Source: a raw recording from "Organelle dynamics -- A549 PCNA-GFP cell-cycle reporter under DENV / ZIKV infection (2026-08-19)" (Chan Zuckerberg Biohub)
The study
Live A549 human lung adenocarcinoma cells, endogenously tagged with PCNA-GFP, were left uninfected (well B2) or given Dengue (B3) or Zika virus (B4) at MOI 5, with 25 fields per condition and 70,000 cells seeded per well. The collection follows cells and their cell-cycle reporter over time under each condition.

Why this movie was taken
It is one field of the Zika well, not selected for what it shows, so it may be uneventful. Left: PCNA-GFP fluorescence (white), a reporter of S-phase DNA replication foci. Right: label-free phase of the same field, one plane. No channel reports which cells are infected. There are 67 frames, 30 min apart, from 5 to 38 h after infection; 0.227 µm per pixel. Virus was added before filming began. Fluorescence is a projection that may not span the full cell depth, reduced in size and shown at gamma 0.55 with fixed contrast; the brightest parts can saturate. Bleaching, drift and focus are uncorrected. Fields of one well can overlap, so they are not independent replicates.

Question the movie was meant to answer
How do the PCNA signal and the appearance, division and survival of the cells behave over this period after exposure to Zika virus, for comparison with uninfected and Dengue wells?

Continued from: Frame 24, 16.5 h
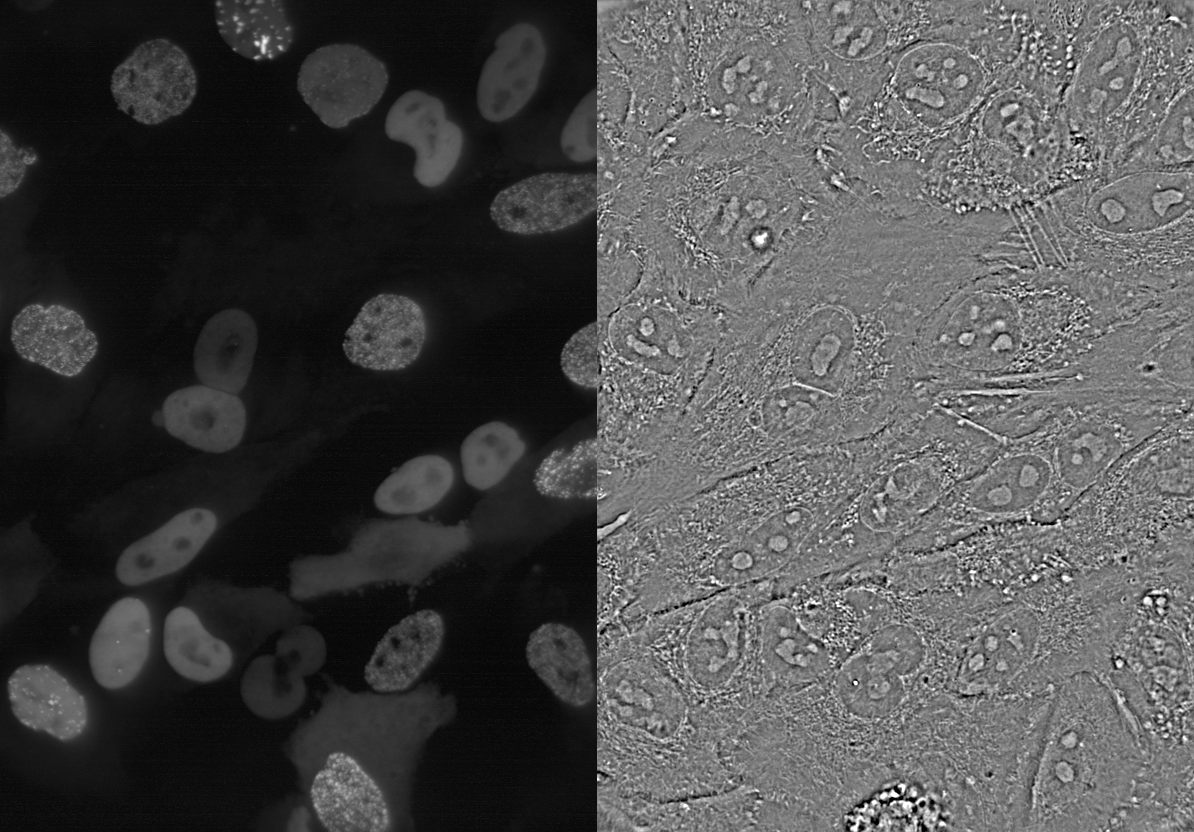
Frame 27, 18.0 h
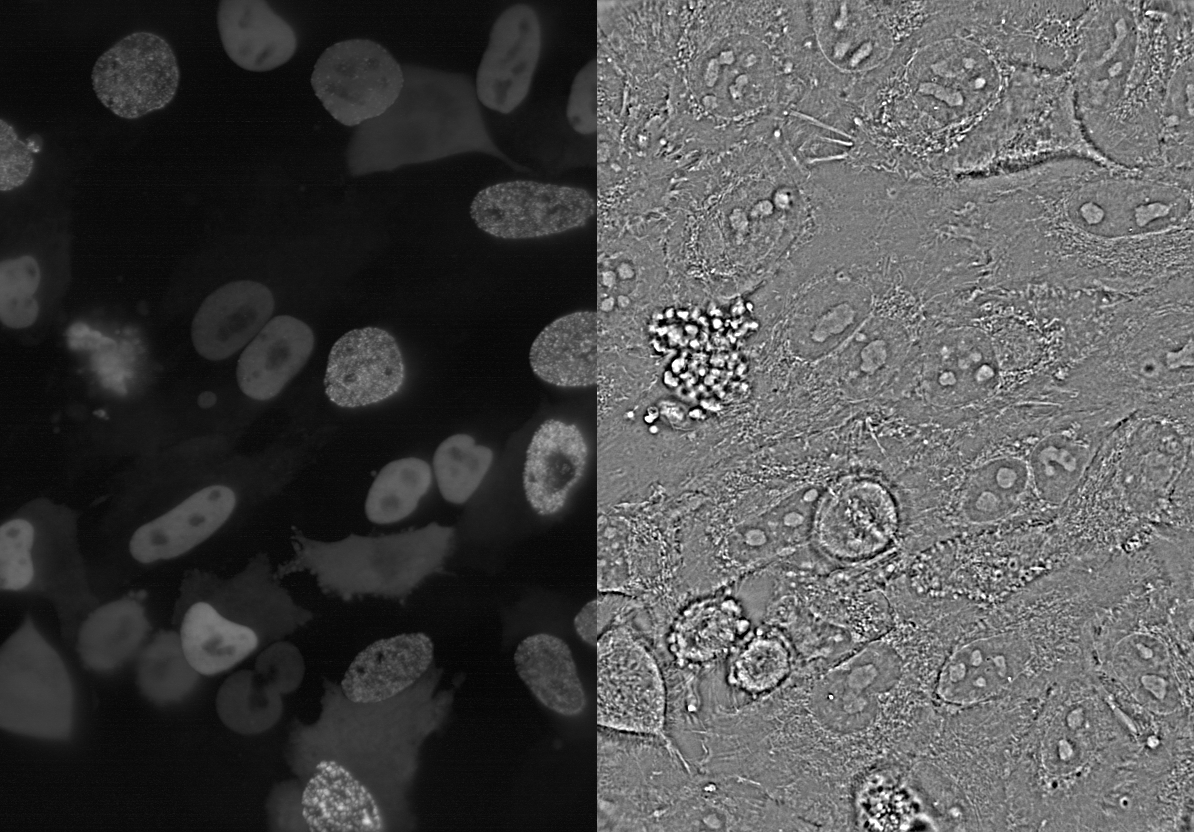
The field shows its first clear death, while neighbours move into mitosis. A left-hand cell with S-phase PCNA foci at 16.5 h has a distorted, lobed nucleus and a blistered surface by 17 h, and by 17.5 h it has broken into rounded vesicles that never respread. That is the course of apoptosis. Zika infection can trigger apoptosis, but one unmarked cell cannot show the cause. The granular lower-edge cell also stays a bubbly cluster for 1.5 h without forming daughters, so death now seems more likely than division.

The two lower-left nuclei that finished S around 16–16.5 h stay smooth through 17.5 h. By 18 h, one is replaced by two round cells with dim PCNA, probably daughters, and the other by an angular cell with dispersed PCNA, probably entering mitosis after a short G2. The upper-right post-S cell has likewise lost its nuclear boundary. Near the centre, a cell with little visible PCNA-GFP retracts, then rounds up with a band resembling a metaphase plate.

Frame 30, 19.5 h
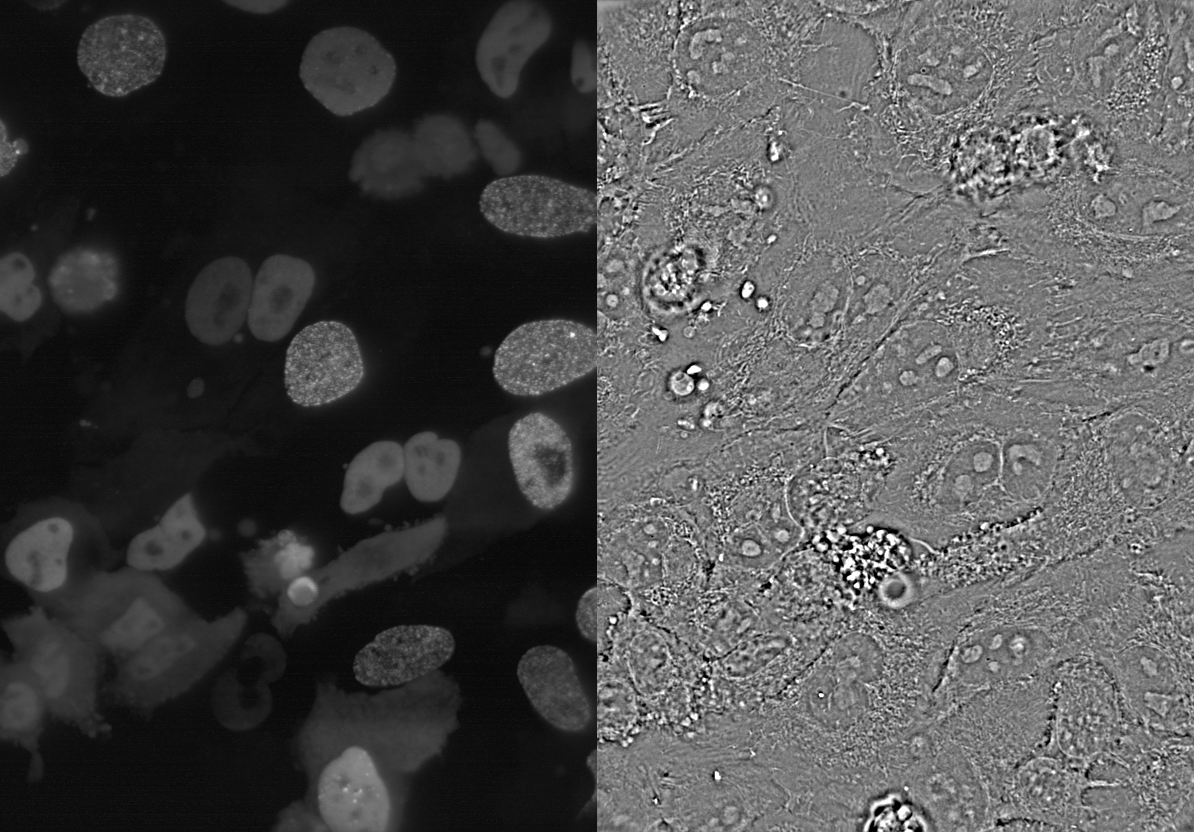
A second clear death accompanies at least three divisions at 18–19.5 h, so cell loss and proliferation now run side by side. The bright, smooth nucleus among the lower-left cells bends by 18.5 h. By 19 h, PCNA fills a small dense clump there, and by 19.5 h the cell is vesicles and a separate round body. Such rapid collapse fits apoptosis, and its smooth PCNA beforehand shows no active S phase. Zika may contribute, but infection is unmarked.

The angular lower-left cell rounds and then spreads, supporting mitosis, while faint nuclei reappear in the neighbouring daughters as they reimport PCNA. The central metaphase cell splits into two blebbing daughters by 18.5 h, and a low-PCNA cell at lower right has a metaphase-like plate at 19 h and a paired, spreading outline afterward. The upper-right mitotic cell forms ragged lobes, probably blebbing daughters, though death remains possible.

The lower-edge nucleus loses nearly all its late-S clusters between 19 and 19.5 h, entering G2.

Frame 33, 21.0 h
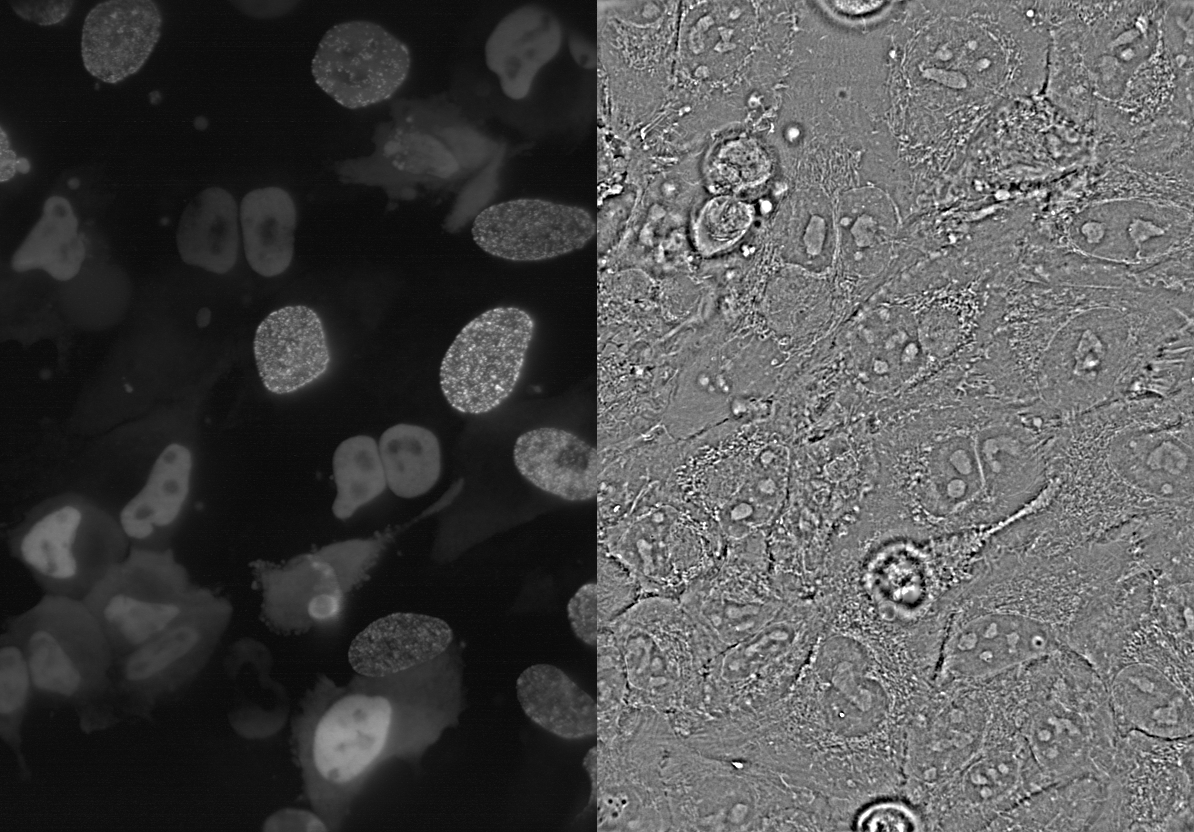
Division continues beside the two deaths, while one undivided nucleus takes up PCNA foci a second time. The nucleus near the top that left S phase between 14 and 15 h has stayed smooth and has not rounded or divided since, yet it gains specks by 20 h and clear foci by 20.5 h. It may be re-entering S without mitosis, which would double its genome again, or loading PCNA at repair sites. In other human cells, damage in G2 can send a cell past mitosis into a tetraploid G1 (PMC12316910), but nothing here reports DNA content or damage.

The ragged upper-right cell spreads by 20.5–21 h into flattened pieces, one with a faint nucleus inside diffuse cytoplasmic PCNA, so division is now much likelier than death. The lower-left daughters also concentrate PCNA in their nuclei as import recovers. At upper left, a low-PCNA cell rounds up, shows a metaphase-like plate at 20.5 h and is two round cells by 21 h.

The lower-edge nucleus loses its last clusters by 20 h, supporting G2. The left-hand dead cell's PCNA fades almost to background, probably leaking as membranes fail. The newer corpse becomes a round body with dimming PCNA against the elongated cell; engulfment is possible, but it may simply lie on top.

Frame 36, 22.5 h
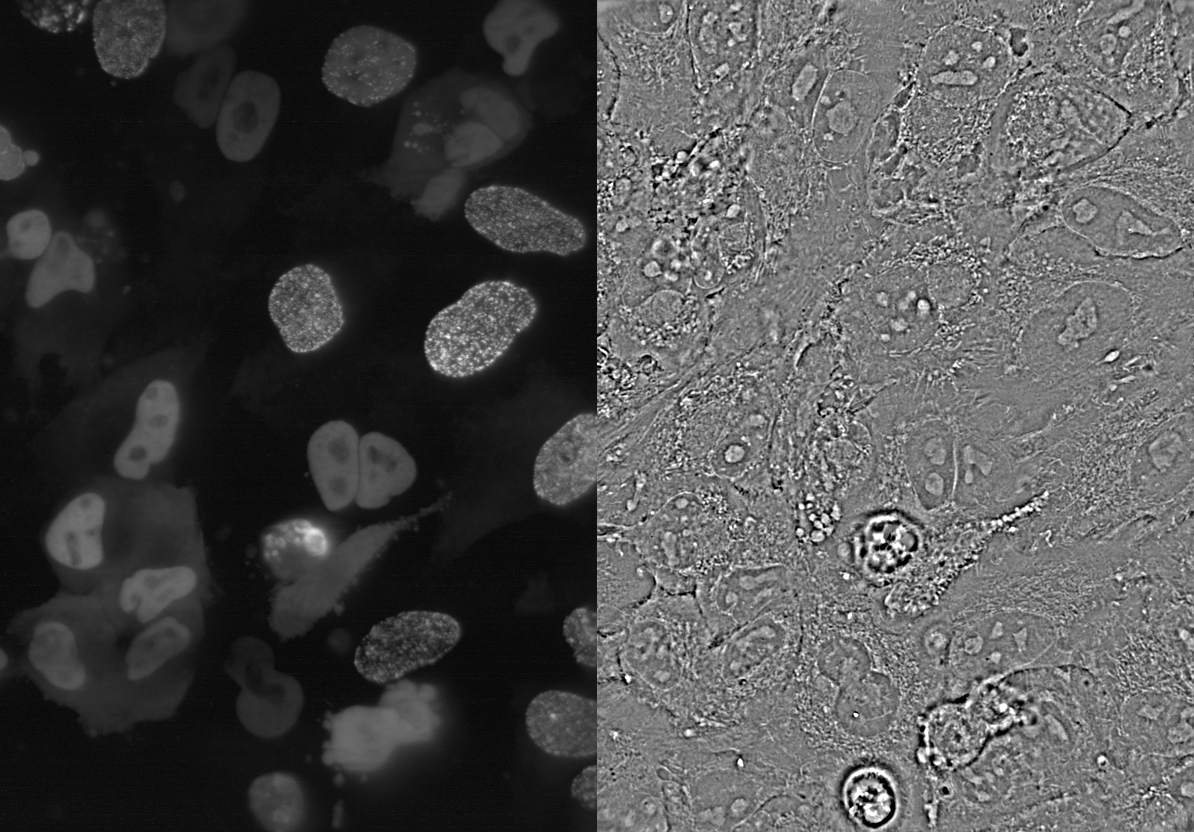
Replication, division and corpse persistence continue together, and one mitosis may have failed to separate its daughters. The upper-right cell rebuilds two sharper nuclei that seem to share one cytoplasm, with a small PCNA-filled piece lacking a nucleus beside them. Failed cytokinesis would leave such a binucleate cell, although two tightly apposed daughters could look the same. Small PCNA-bright bodies beside one of the nuclei could be micronuclei or vesicles.

The bright, smooth nucleus near the lower edge has lost its boundary: its edge softens by 22 h, then PCNA fills a retracted, ragged cell at 22.5 h. It left S phase about three hours earlier, so mitotic entry after G2 is likely. Apoptosis would also open the nucleus; earlier ragged cells here respread, so blebbing alone cannot decide it.

The upper-left daughters flatten by 21.5 h, but their cytoplasm remains granular and vesicle-rich, which could reflect stress. The strongly focal nucleus right of centre develops coarser foci, consistent with progress through mid S. The corpse by the elongated cell brightens into a round, vesicular body from 21.5 h and lies outside that cell's narrowing outline, weakening the engulfment idea; focus may affect its brightness. The rounded lower-edge cell still has not respread, favouring death.

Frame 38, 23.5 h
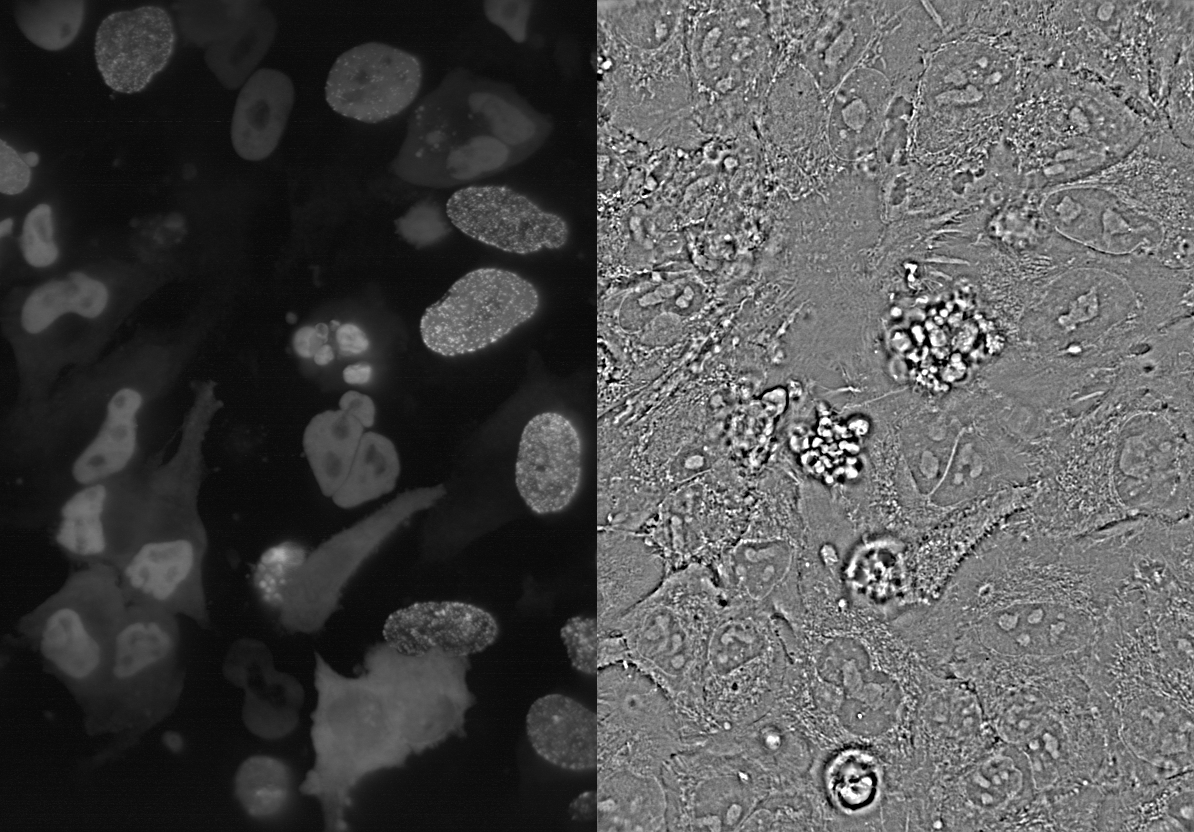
An actively replicating cell dies by apoptosis within an hour. The focal nucleus near the centre, which gained its first S-phase foci at 10 h, is a shrunken, bent body without discrete PCNA foci at 23 h, while its cytoplasm draws in and blebs; by 23.5 h the nucleus has broken into several rounded pieces inside a cluster of vesicles. Caspase-driven nuclear fragmentation probably underlies this, and the forks lost their clamps as the cell failed. Just below and to the left, a granular cell with little PCNA signal contracts into a bubbly cluster, and a second beside it does the same by 23.5 h; both are probably dying. Deaths are accumulating, which could reflect infection, but no marker shows it.

The ragged lower-edge cell instead spreads flat, arguing against apoptosis. PCNA still fills it without a clear nucleus, as in early mitotic exit, but two daughters are not resolved. One of the paired central nuclei gains a rounded bud, perhaps a herniation.

Replication persists nearby: the upper-left corner nucleus loses its clusters by 23 h, probably finishing S.

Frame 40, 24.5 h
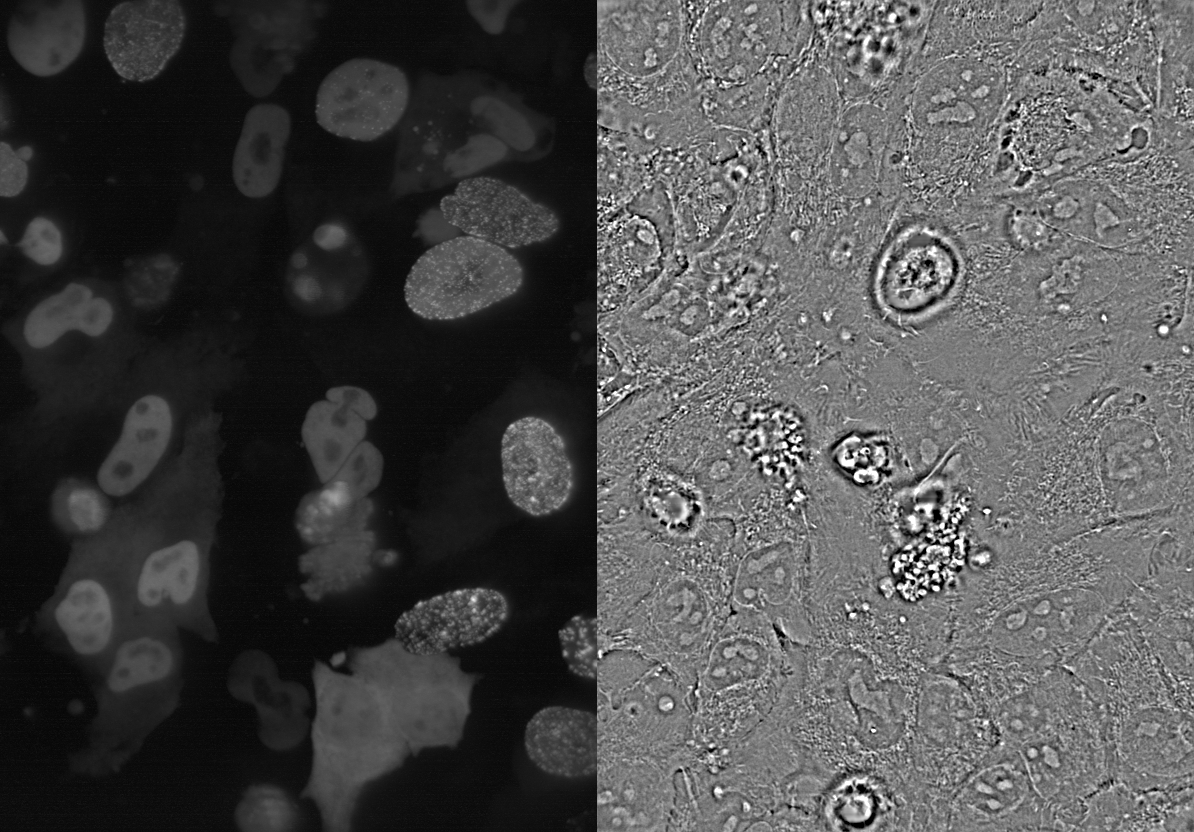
Death now spreads to several cells at once, outpacing any division visible in this interval. The elongated cell, which never showed a clear nucleus, pulls in its long tail and breaks into beaded blebs by 24 h, then contracts further beneath the older corpse, so it is probably dying by apoptosis. A left-hand cell follows: its folded, smooth nucleus becomes a compact round body inside a blebbing cell within half an hour. At the upper edge, a low-PCNA cell also turns granular and vesicular, though death there is less certain.

The central apoptotic cell changes from a vesicle cluster into one swollen, rounded body with fewer PCNA pieces, probably secondary necrosis as its membrane fails. Clustered deaths near 24 h fit a viral effect, but infection remains unmarked.

Survivors still replicate: PCNA clusters coarsen in the lower-right nucleus, suggesting mid to late S. The flattened lower-edge cell still lacks a clear nucleus two hours after its boundary opened. The daughters born here at 5–5.5 h were by then about five times brighter in the nucleus than the cytoplasm, but daughters in uninfected fields could take several hours to reach even twofold, so slow reimport after mitosis remains possible.

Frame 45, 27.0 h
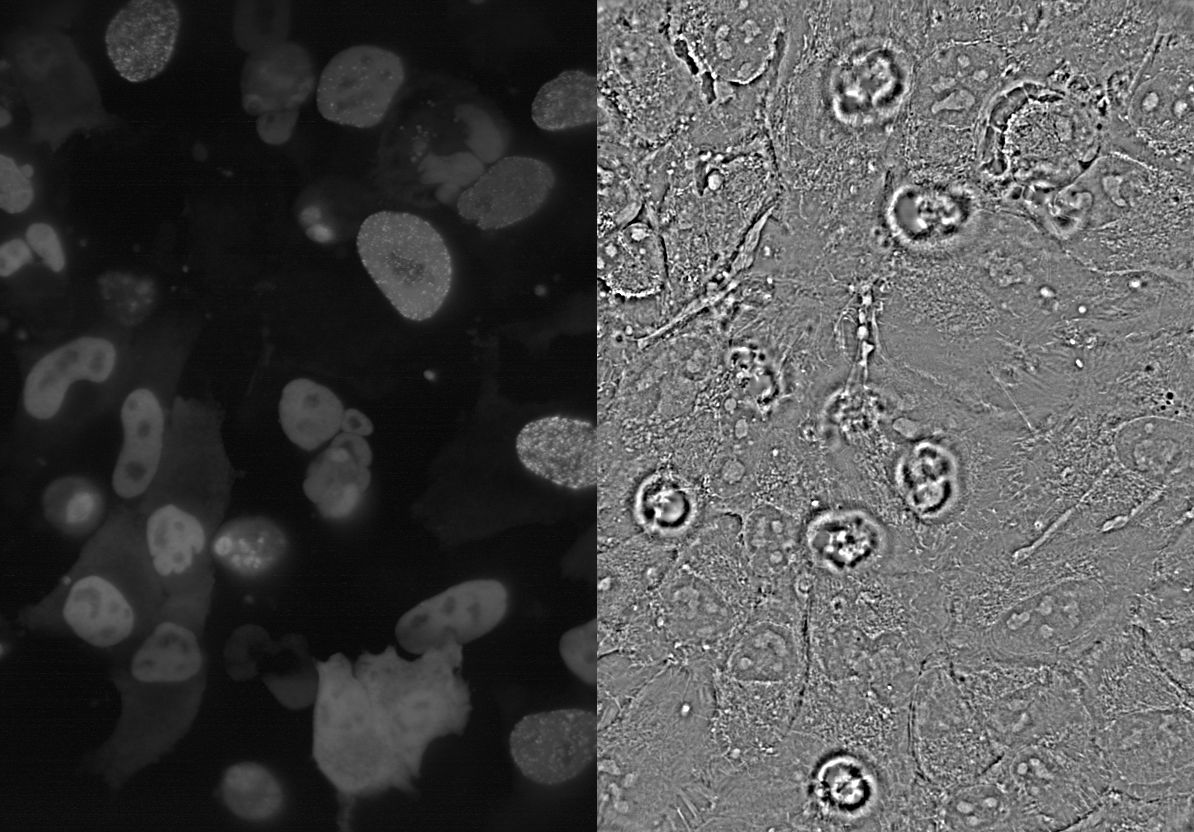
DNA replication still runs to completion while recently opened nuclei recover poorly. The nucleus above the flat lower-edge cell gathers PCNA into bright, separate clusters through 26 h, then clears them by 26.5 h, confirming late S and entry into G2 about 13.5 h after its first foci. A right-edge nucleus probably finishes by 25.5 h.

The flat lower-edge area now shows two nucleus-like regions with nucleoli, which favours two daughters of a mitosis at about 22.5 h. Four hours on, they are only about 1.4 times brighter than their cytoplasm, so nuclear import or retention is weak. The upper-left corner cell loses its nucleus at 25.5 h, about two and a half hours after leaving S, rounds at 26 h and spreads by 26.5 h with PCNA throughout; mitosis is likely, but paired daughters are not visible.

The elongated cell keeps shrinking into a compact mass, supporting death, while the PCNA-speckled corpse moves clear of it. The upper-edge granular cell rounds up without forming daughters, so death there is now likelier. The central nuclear bud becomes a small separate body, resembling a micronucleus.

The upper-right cell with paired nuclei develops large clear compartments along its margin, possibly vacuoles. Zika causes vacuoles in neural progenitors (PMC7697661), but these could be gaps between cells.

